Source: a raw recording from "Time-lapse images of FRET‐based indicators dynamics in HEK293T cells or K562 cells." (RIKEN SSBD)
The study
Protocadherins are cell-surface adhesion proteins involved in neuronal self-recognition. FRET indicators of their binding between cells were tested in live human HEK293T cells. Two separately transfected populations were mixed and imaged 24 h later: one expresses mouse protocadherin γB2 with the donor mTurquoise2 in extracellular domain EC1, the other γB2 with the acceptor Venus in EC5. Both lack the intracellular domain and here carry original, pre-optimization linkers.

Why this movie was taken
It is one of a set of one-minute close-ups comparing original with optimized linkers and matched with mismatched protocadherin pairs. Top, cyan: donor (405 nm excitation). Bottom, yellow: the same field, acceptor excited directly at 515 nm (not a FRET channel). Single confocal plane, 60x, 27.6 x 7.2 µm, 0.046 µm per displayed pixel; 60 frames, about 1.03 s apart, 0 to 60.9 s. Between frames 10 (9.3 s) and 11 (10.4 s) a brief full-power 515 nm pulse was aimed at a 2.8 µm circle (not drawn), centred about 80% from the left and 37% from the top of each panel. Donor brightening there would indicate FRET. Lightly smoothed, enlarged 3x, fixed contrast per channel, no drift or fading correction.

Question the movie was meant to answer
Does donor signal in the targeted spot change after the pulse, and how does each channel behave there and elsewhere over time?

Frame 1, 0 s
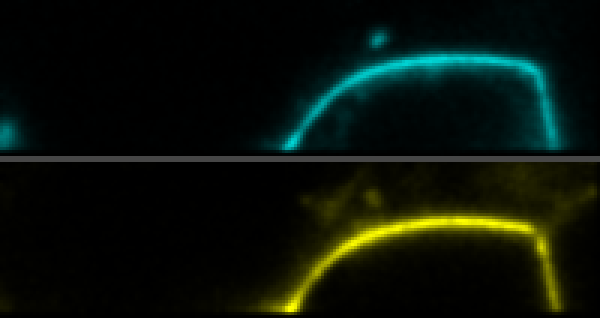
Two HEK293T cells appear to be holding each other through protocadherin γB2. In other work, γ-protocadherins bind identical partners across the cell gap, with EC1–EC4 of opposing molecules overlapping head to tail (PMC5106212), and the related γB4 without its intracellular domain packs into an ordered zigzag array between HEK293 cells (PMC11830823). That antiparallel arrangement should bring mTurquoise2 in EC1 of one cell near Venus in EC5 of the other, although the original linkers may not place the dyes well for energy transfer.

Before the pulse, donor and acceptor already trace the same continuous arched contact, far brighter than the surrounding membrane, so both proteins have concentrated where the cells meet. Faint donor signal lies on the concave side and faint Venus on the convex side, so the donor cell is probably inside the arch. A small punctum on the convex side carries donor, with a weaker Venus spot centred about 0.3 µm away; the pair may be internalized contact material, but one plane cannot show this.

Shared location at this resolution shows enrichment, not nanometre proximity. The pulse is aimed at Venus on the arch's crown, toward its sharper bend; if Venus is quenching nearby mTurquoise2, the donor should brighten there. How quickly Venus returns will indicate how mobile the bound protein is.

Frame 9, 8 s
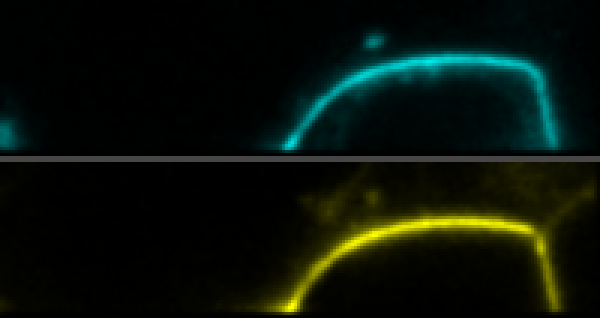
The contact holds steady over these eight seconds, which gives the baseline the bleach needs. Donor and acceptor γB2 keep the same arch with no gaps or local shifts, as expected if binding across the gap and cis contacts hold the protein in place. A steady pattern cannot exclude molecules exchanging within it, though. Venus on the arch dims slightly, probably from bleaching by the imaging light, while mTurquoise2 shows no clear trend.

Small donor-bearing bumps on the donor-cell side of the crown change from frame to frame without matching Venus bumps. They may be vesicles or membrane folds carrying unpaired donor protein. The punctum in the acceptor-side region wobbles by a fraction of a micrometre but stays nearby, so it is probably loosely confined.

A faint Venus line runs outward from the sharper bend, and the arch beyond it carries less Venus. This may be a junction where a second, weaker-expressing cell takes over the contact.

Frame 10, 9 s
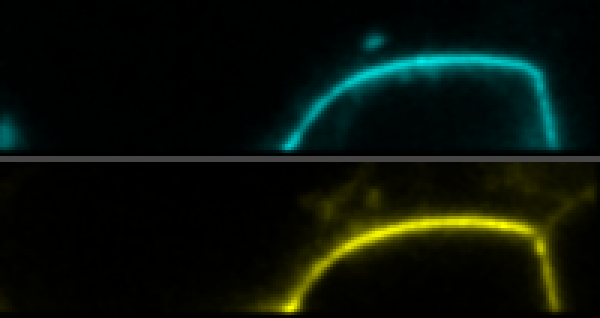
The contact does not visibly change over this last second before the pulse. Donor and acceptor γB2 still form one unbroken arch, and Venus is still intact along the crown where the pulse will land. Any sudden local loss of Venus in the next frame can therefore be assigned to the pulse. Small brightness differences along the arch, including near the sharper bend, are no larger than frame-to-frame flicker.

The donor-bearing bumps under the crown stay in the same two places over this second, still without matching Venus bumps. That favours membrane folds or vesicles held at the donor cell's surface over freely moving ones, though one second is short. Faint Venus patches inside the presumed acceptor cell shift slightly while the arch stays put. They are probably mobile vesicles or other internal membranes carrying γB2, but the signal is close to noise.

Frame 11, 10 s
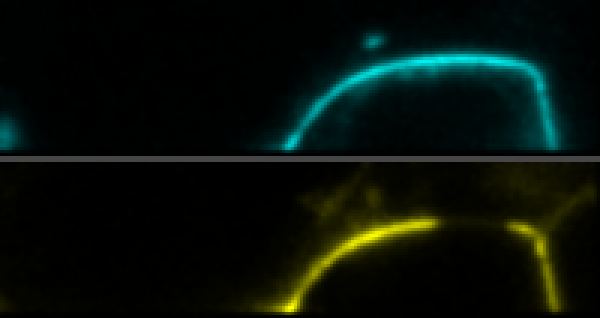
The pulse has destroyed Venus in the crown of the contact without visibly disturbing the adhesion, and the donor there has brightened at once. Acceptor signal falls to about a tenth over roughly 3.5 µm, somewhat wider than the targeted circle, and the stretch toward the sharper bend loses about a fifth. mTurquoise2 continues unbroken, so the γB2 molecules there are probably still bound, with dark acceptors. The cut ends of the Venus arch remain abrupt, so little unbleached γB2 has entered within the second or less since the pulse. That fits protein held in a slow lattice, but this is too early to judge mobility.

Donor γB2 in the bleached crown is about 15% brighter than before, some ten times its earlier frame-to-frame scatter of about 1.4%, while the rest of the arch stays level. That is what is expected if Venus had been drawing energy from mTurquoise2 a few nanometres away, so some opposing EC1 and EC5 tags are probably close enough for FRET. Two artefacts could contribute: a cyan-emitting product of bleached Venus, and direct brightening of the cyan protein by yellow-exciting light, which reached 10–15% for older CFPs (PMC3072413). Persistence would rule out flicker, though not these.

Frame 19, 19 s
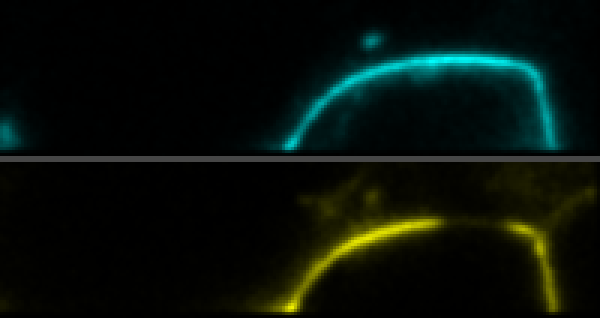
ΓB2 in the contact is exchanging only very slowly. Over nine seconds the cut ends of the Venus arch soften by a few hundredths of a micrometre, while their positions do not move, and the middle of the bleached crown rises only from about 9% to 11% of its earlier signal. A freely diffusing membrane protein, at roughly 0.1 µm²/s, would blur each edge over more than a micrometre in that time, so most acceptor molecules are probably held by binding across the gap and in cis. The trace gained in the middle may be a small mobile fraction or Venus recovering from a dark state. Venus also fades a little along the unbleached arch, probably from imaging.

Donor γB2 keeps its gain: the bleached crown stays about 18% brighter than before the pulse, while the contact on either side is level within 2%. This rules out flicker and fits lasting release of mTurquoise2 from FRET, with the artefacts above still possible contributors.

The two donor bumps under the crown blend into one broader patch by 18–19 s, so they can slide along the donor cell's surface. The faint Venus line beyond the sharper bend curves in the last frame, perhaps flexible membrane moving beside a stationary contact.

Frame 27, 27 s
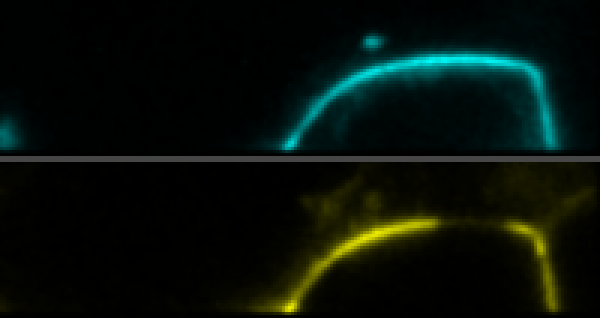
The γB2 lattice is barely exchanging molecules. Seventeen seconds after the pulse, the Venus gap is still about 3.5 µm wide and nearly dark in the middle, and its ends have not advanced. Most acceptor γB2 is probably locked in by binding across the gap and in cis. Because these constructs lack the intracellular domain, direct anchoring through that domain cannot explain the immobility. The remaining Venus arch keeps fading slightly, probably from imaging, which could hide a trace of recovery.

mTurquoise2 in the bleached crown holds its gain of about 18%, neither decaying nor growing. Donor release that lasts as long as the acceptors stay dark is what FRET between trapped partners predicts.

The donor patch beneath the crown persists but looks more smeared, so that material probably stays attached. The punctum on the acceptor side changes more: its donor signal brightens by about a fifth, and its two labels, about 0.2 µm apart before, draw to within about 0.1 µm. It has probably turned or moved more fully into the focal plane.

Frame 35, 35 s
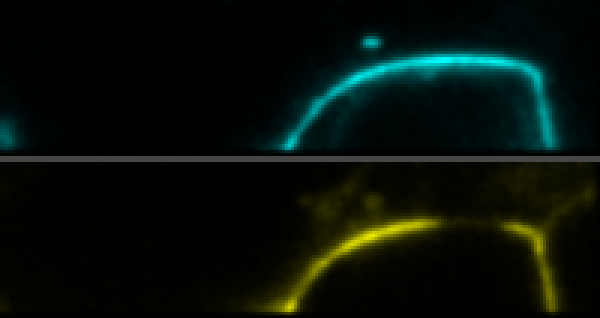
The bleached patch of acceptor γB2 stays in place, so the contact's molecules are still hardly exchanging 25 s after the pulse. The Venus gap remains about 3.5 µm wide, with only a trace of signal through its middle and no advance from either side. The whole arch has slid about 0.1 µm since the start, equally in both channels, and the gap has moved with it; this is sideways drift of the cells or stage, not recovery.

mTurquoise2 in the bleached crown remains about 20% brighter than before the pulse, while the flanking contact stays within about 3% of its starting level. The gain is thus confined to where Venus was destroyed, as local FRET release predicts.

Donor material beneath the crown is still present and more compact again, as a fold or vesicle shifting slightly in focus would look. The punctum on the acceptor side brightens further in the donor, with its Venus now nearly coincident, while the faint Venus line beyond the bend keeps flexing, like free membrane beside a stiffer contact.

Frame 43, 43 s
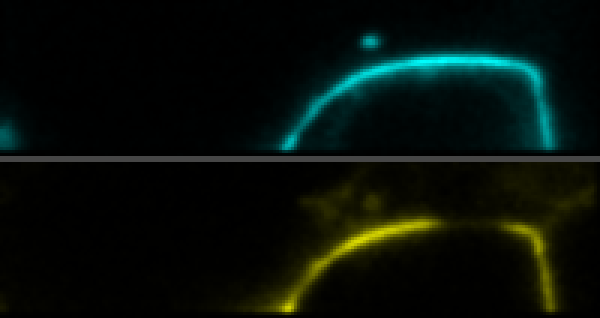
The γB2 contact stays essentially locked, now about 33 s after the pulse. The Venus gap is still roughly 3.5 µm wide, with only a trace of signal in the middle and no advance from either end. A freely diffusing membrane protein, at roughly 0.1 µm²/s, would have refilled about half of the middle by now. Most acceptor γB2 is therefore probably trapped by its binding partners. Recovery by fresh delivery is not visible either, as expected over half a minute. The surviving Venus arch fades slightly, probably from imaging.

mTurquoise2 in the bleached crown stays about 20% brighter than before the pulse, with little change elsewhere on the contact. Donor molecules there remain unquenched because their acceptors stay dark and are not replaced, so the steady gain and the empty Venus gap support each other.

The donor patch beneath the crown persists in one place, favouring a fold or vesicle held near the membrane. Diffuse donor signal also lines the inside of the steep limb with no Venus match, so it is probably unpaired γB2 within the donor cell rather than out-of-focus contact.

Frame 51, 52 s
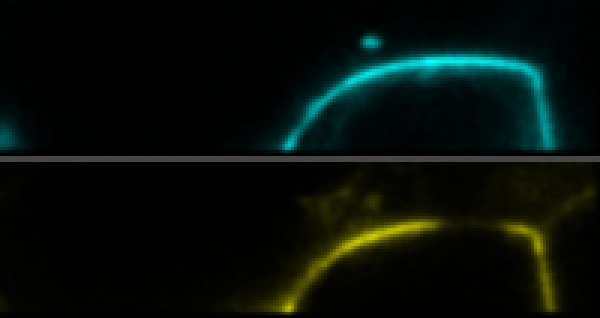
Acceptor γB2 remains almost locked in the contact 42 s after the pulse. The Venus gap still spans about 3.5 µm, its ends have not moved inward, and the trace in its middle does not clearly grow, so it may be Venus that escaped bleaching rather than protein that arrived. Only acceptor mobility is being tested. Donor γB2 was not bleached, so its steady arch would look much the same whether those molecules exchange or not, although their binding to trapped partners probably holds them too.

Because the acceptors have stayed dark, any release of mTurquoise2 from FRET should persist as a brighter segment matching the gap, and it does. The crown is still about 20% above its level before the pulse, and the gain falls away near the gap's two ends, sharply toward the bend and more gradually on the other side. This favours modest FRET with these linkers.

The faint Venus line beyond the bend bows again while the contact keeps its shape. The donor patch under the crown still varies in sharpness in one place, as expected for a tethered fold or vesicle.

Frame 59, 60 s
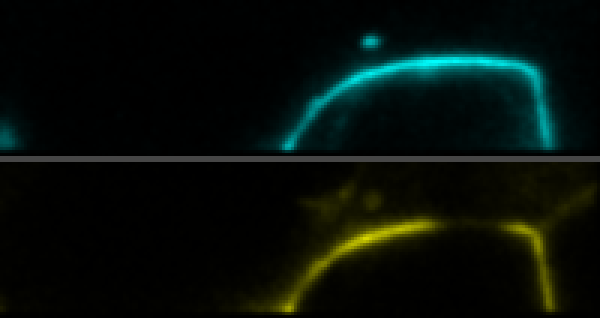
Acceptor γB2 remains locked in the contact 50 s after the pulse. The Venus gap still spans about 3.5 µm, with neither end advancing and only a trace in the middle. Its edges have blurred only from about 0.35 to 0.5 µm, which corresponds to acceptors diffusing at roughly 0.001 µm²/s, far slower than typical free membrane proteins. Binding across the gap and in cis probably traps them, though this movie cannot separate the two.

The contact keeps its shape: apart from a shared drift of nearly 0.2 µm in both channels, the arch does not bend, and a slight unevenness in its shallow limb was already there many seconds earlier.

mTurquoise2 ends the minute still about 20% brighter in the bleached crown than before the pulse, while the flanking contact has gained only a few percent. The pair therefore adheres well and shows modest FRET with the original linkers: a donor gain of this size means roughly 16% of donor energy was being lost to Venus, averaged over paired and unpaired molecules. Longer distances, poor dye orientation or donors without a labelled partner could each keep it that low. Any cyan product of bleached Venus would make the true value lower.

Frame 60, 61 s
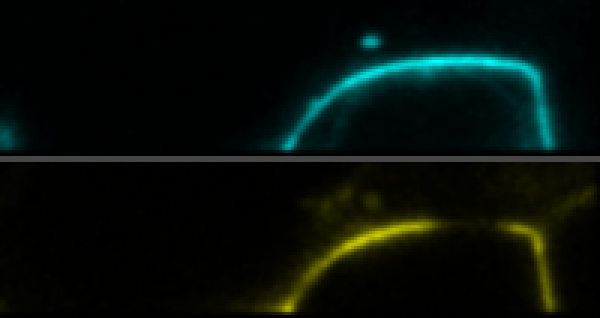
The γB2 contact does not visibly reorganise over this last second. The Venus gap keeps its width and nearly dark middle, and mTurquoise2 still runs brighter through that stretch than it did before the pulse. The movie therefore ends with most acceptor γB2 held in place about 50 s after the pulse and a local donor gain that has lasted all that time, as release from modest FRET would.

The shallow limb shows no new bend in either channel. Faint Venus patches inside the presumed acceptor cell rearrange again and the line beyond the bend changes slightly, near the noise level, while the contact stays put. That contrast fits looser γB2-bearing membranes beside a stable adhesion. Comparison with mismatched pairs would be needed to show that matched binding causes the trapping, and a donor-only contact given the same pulse would show how much of the donor gain is optical artefact.

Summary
Two HEK293T cells appear to hold each other through γB2, with a donor cell inside an arched contact. In other work, γB2 binds identical partners head to tail across the gap (PMC5106212), and the related γB4 without its intracellular domain forms ordered arrays between HEK293 cells (PMC11830823). Here, both labels are concentrated along the same arch from 0 s. The pulse removed about 90% of Venus from 3.5 µm of the crown by 10 s, while the contact stayed continuous and mTurquoise2 brightened there at once.

For the next 50 s the gap filled very little. Its ends stayed where they were on the contact, apart from a shared drift of nearly 0.2 µm, and their edges blurred only from about 0.35 to 0.5 µm, giving roughly 0.001 µm²/s. The middle stayed near a tenth of its earlier signal, so most acceptors exchange extremely slowly, probably trapped by binding. Venus also fades by about a quarter along the unbleached arch, probably from imaging, while mTurquoise2 hardly changes there.

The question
Yes: donor signal in the targeted spot rises. It is about 15% higher in the first frame after the pulse and stays 18–22% higher through 61 s, against an earlier scatter of about 1.4%. The gain covers about the same stretch as the Venus gap, falling off more gradually on the side away from the sharper bend; elsewhere the donor changes by only a few percent. Venus is lost locally at 10 s and stays lost; elsewhere it fades slowly.

This is the pattern expected for modest FRET, an apparent efficiency of about 16% with the original linkers. Three sister recordings with these linkers gained about 9–17% in the spot, and two with optimized linkers about 26–34%, at similar Venus loss. A fixed cyan product of bleached Venus therefore cannot easily explain all of the signal, though cell-to-cell expression also differs. Such a product, or direct brightening of the cyan protein by the pulse (10–15% in older CFPs, PMC3072413), may still contribute. Donor-only and mismatched contacts would decide how much.

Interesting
1. Acceptor γB2 hardly moves (10–61 s) despite lacking its intracellular domain. Extracellular trans and cis binding may be enough to trap it, in line with the ordered arrays of truncated γB4. I am confident of the slow recovery, less of the cause. Bleach γB2 on contact-free membrane, then test trans- or cis-binding mutants and bleach the donor too.

2. A punctum on the presumed acceptor side carries donor and weaker Venus. The two spots lie about 0.2 µm apart until about 22 s, then nearly coincide as the donor brightens. The acceptor cell may have pulled in adhesion material together with its neighbour's γB2. This is uncertain, because one plane cannot exclude a membrane protrusion or two adjacent structures. Z-stacks, a membrane dye in the donor cell, an endocytic marker and endocytosis inhibitors would test it.

3. A faint, flexing Venus line meets the contact at the sharper bend, beyond which Venus is weaker. Two acceptor cells with different expression may meet the donor cell there. This is a moderately supported guess; the line could be a membrane fold. A wider field with a membrane label would show the cell borders, and bleaching across the bend would test whether γB2 crosses it.

